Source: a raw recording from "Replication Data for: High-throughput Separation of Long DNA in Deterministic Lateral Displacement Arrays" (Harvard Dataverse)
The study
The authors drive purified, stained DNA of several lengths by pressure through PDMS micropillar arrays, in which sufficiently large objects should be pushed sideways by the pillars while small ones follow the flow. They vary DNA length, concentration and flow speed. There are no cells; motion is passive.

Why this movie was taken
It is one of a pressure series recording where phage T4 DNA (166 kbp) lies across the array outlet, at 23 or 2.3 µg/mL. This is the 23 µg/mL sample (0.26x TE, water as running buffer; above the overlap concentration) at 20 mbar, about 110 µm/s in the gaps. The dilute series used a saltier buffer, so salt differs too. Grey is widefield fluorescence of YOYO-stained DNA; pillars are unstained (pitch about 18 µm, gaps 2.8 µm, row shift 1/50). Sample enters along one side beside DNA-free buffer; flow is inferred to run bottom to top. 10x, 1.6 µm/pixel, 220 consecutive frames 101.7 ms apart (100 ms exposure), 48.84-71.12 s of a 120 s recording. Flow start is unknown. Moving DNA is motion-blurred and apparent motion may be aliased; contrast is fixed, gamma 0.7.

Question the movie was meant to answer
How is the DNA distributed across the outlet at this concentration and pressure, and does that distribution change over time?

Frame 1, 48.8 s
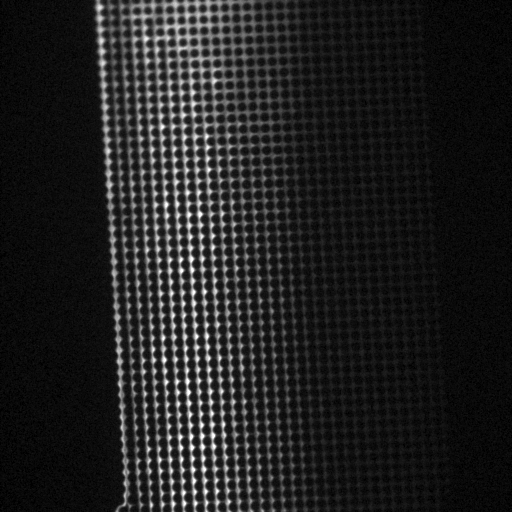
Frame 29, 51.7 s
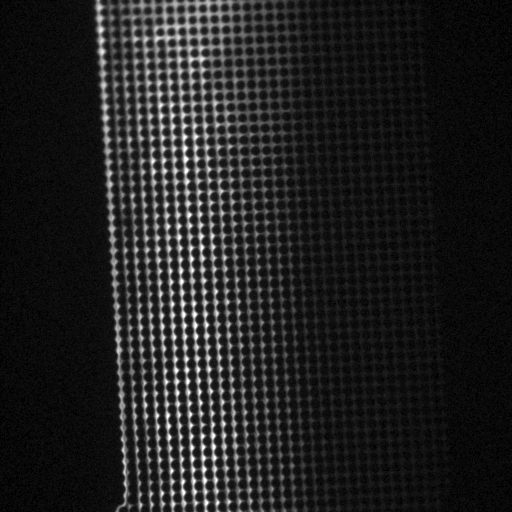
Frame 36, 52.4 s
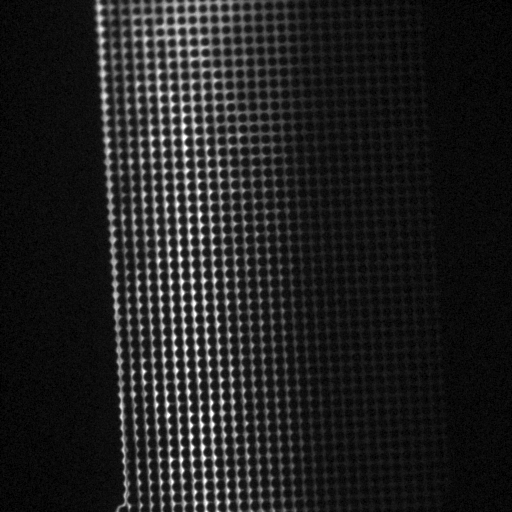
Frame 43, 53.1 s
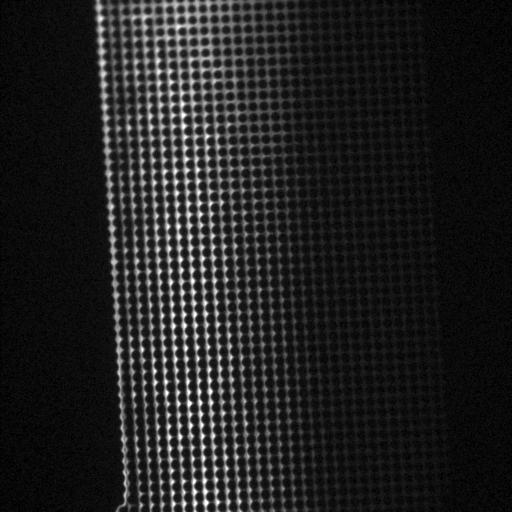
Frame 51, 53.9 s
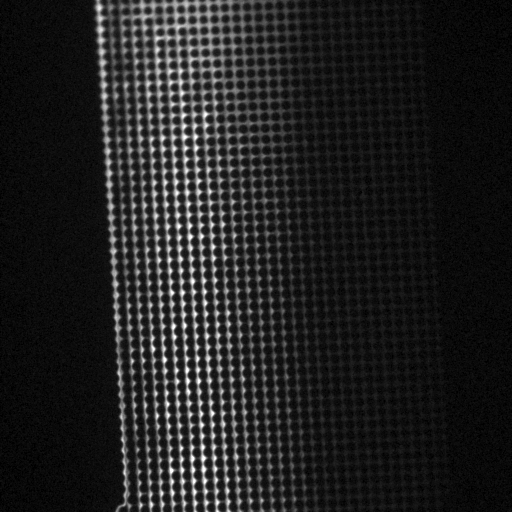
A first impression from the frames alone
DNA bridges the spaces between pillars farther upstream on the sparser inner flank than in the DNA-richest lanes. Seen: throughout, the inner-flank lanes carry less DNA, yet they show a grid of filled spaces between successive pillars farther upstream. At the same rows the denser peak lanes still look like separate streamwise lanes, and they become bridged only nearer the exit. The border therefore slopes against the simplest expectation that bridging begins where DNA is most crowded. Inference: the control may be local stretching or flow speed, the sideways concentration gradient, or material history, rather than concentration itself. Dense lanes might keep coils stretched and the spaces behind pillars depleted for longer, while sparser lanes relax or mix sooner. A tilted focal plane could also give an oblique border, although it would not explain the measured slowing of moving portions.

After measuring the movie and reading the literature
DNA fills pillar gaps along a slanted border
In one movie of a crowded DNA stream moving slowly through a pillar array, DNA starts to fill the narrow spaces between successive pillars along a steady slanted line, and the side of the stream a lane lies on predicts where this starts better than how much DNA the lane carries; the cause is not established.

What is missing comes first: no replicate, uniform dye or mirrored loading exists in this set, the dilute controls differ in salt, and a crossflow test gave mixed results. The cause is therefore open.

The pattern itself is real. The DNA stream runs up the left of the array. Upstream, DNA travels in separate lanes and the narrow spaces between successive pillars are nearly empty; toward the outlet they fill. At rows 8-12 the bridge-to-throat ratio is 0.4-0.6 in the peak lanes and about 1.5 in lanes carrying under half their DNA. The slanted border appears in 22 of 22 short time blocks of this movie, so averaging did not make it. It survives subtraction of the faint fluorescence that fills the rest of the array. Focus softens toward the exit, but at a given row the inner flank is as sharp or sharper, so blur cannot explain the slope.

"Sparser lanes bridge first" is only half right. Onset follows position across the stream, about two rows further upstream per lane to the right, then a plateau. Sparse outer lanes bridge last: lanes 2-3 carry as much DNA as lane 10 yet start 16-18 rows nearer the exit. Local pattern speed does not decide it either. The densest lanes are the slowest, and lanes of similar speed differ.

I first favoured sideways leakage from slow dense lanes to the faster flank. The check weakened that. The flowing-lane signal shifts right only downstream of row 12-14, after flank bridging has begun at rows 22-27; an earlier larger shift included the bridge light itself. Inside the bridged zone the left lane leads the gap, well above a time-shifted null, but gap-to-right lag is no stronger inside than outside, and left-to-right lag has the wrong sign for simple crossing. Filling and holding of DNA in low-flow spaces is now slightly preferred, with leakage, outlet geometry and material history open.

No other movie firmly repeats it (0 of 4). The concentrated 1000 mbar movie has a wandering patch near the exit with a similar slope in 2 of 10 snapshots. Dilute 20 mbar shows no downstream filling.

The source paper calls slow concentrated streams stable and does not mention the pattern. PMC10603618 reports depleted dead zones and later accumulation between pillars. What remains new is the steady, side-ordered, slanted onset in a displaced band, seen in one movie.

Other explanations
(a) Net rightward crossflow through the gaps from slow dense lanes to the faster flank: about 30%. For: peak lanes slow from 0.37 to 0.32 pitch/frame toward the exit while lanes 15-17 speed up from about 0.50 to 0.56-0.59; the speed-weighted centroid of flowing (node) signal moves from 7.49 to 8.15 between rows 12-22 and 0-8. Against: that node centroid is flat (7.47, 7.49, 7.49) over rows 45-12, although flank bridging starts at rows 22-27, so drift follows rather than precedes onset there (throat signal drifts a little earlier, 7.13 to 7.34); the earlier whole-cell shift (7.46 to 8.19) includes the bridge light itself; bridge-to-right lag is no higher inside (0.078) than outside (0.089); left-to-right lag is negative inside and outside (-0.117, -0.224), the opposite of simple crossing.
(b) Outlet geometry at any concentration: about 15%. Onset lies near the exit; dilute 20 mbar lacks it, but salt differs.
(c) Local stretching or flow speed alone: about 5%. Peak lanes are the slowest, and lanes 2 and 10 move alike (0.37-0.41 and 0.36-0.42 pitch/frame) with onsets 4 and 22. Pattern speed is not fluid velocity and could be aliased. A material-history difference between sides stays open.
(d) Low local DNA alone: under 5%; outer lanes contradict it.
(e) Focus, halo, clipping or display: about 5% for the slanted border. Averaging could not create it: it is in 22 of 22 short blocks. The 100 ms exposure blurs along lanes and could hide bridge structure. The excerpt shows only 22 s, so its origin is unknown.

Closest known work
Nearest: PMC10603618 (opened with find terms): lambda DNA above overlap in triangular-pillar arrays; stable DNA-depleted dead zones form as flow rises from zero, "similar to what we see for circular pillars", then vortices that accumulate and shed DNA. Same: depleted gaps and DNA accumulation in them. Left as new here: a stationary onset line, slanted across a side-loaded band and ordered by side rather than local signal.
PMC10893274 (opened with find terms): quadratic, hexagonal, disordered and sparse arrays; dark stagnation zones in streamwise gaps, accumulation and shedding. No lane-resolved onset in the passages read.
PMC9611613 (source paper, read).
PMC11506467 (DLD boundary effects) and PMC5827740 (DLD with viscoelastic fluid): abstracts only.
The group's earlier report on waves in DNA solutions in obstacle arrays was not found in this library.

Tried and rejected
Focus tilt as cause of the slope: blur varies the wrong way across lanes. Mixing with the faint component: removed, border stays. Local DNA as control: raw correlation -0.72 (lanes 2-16) and -0.97 (lanes 7-16) in a check, but equal-signal lanes on opposite sides differ by 16-18 rows. Speed as sole control. Crossflow as the leading explanation: demoted after the flowing-lane centroid and null-tested lags. Change over time: none seen. Coarse lag tracking replaced by sub-step peaks. The 1000 mbar onset was too noisy at the band edge. Some searches returned nothing on point.

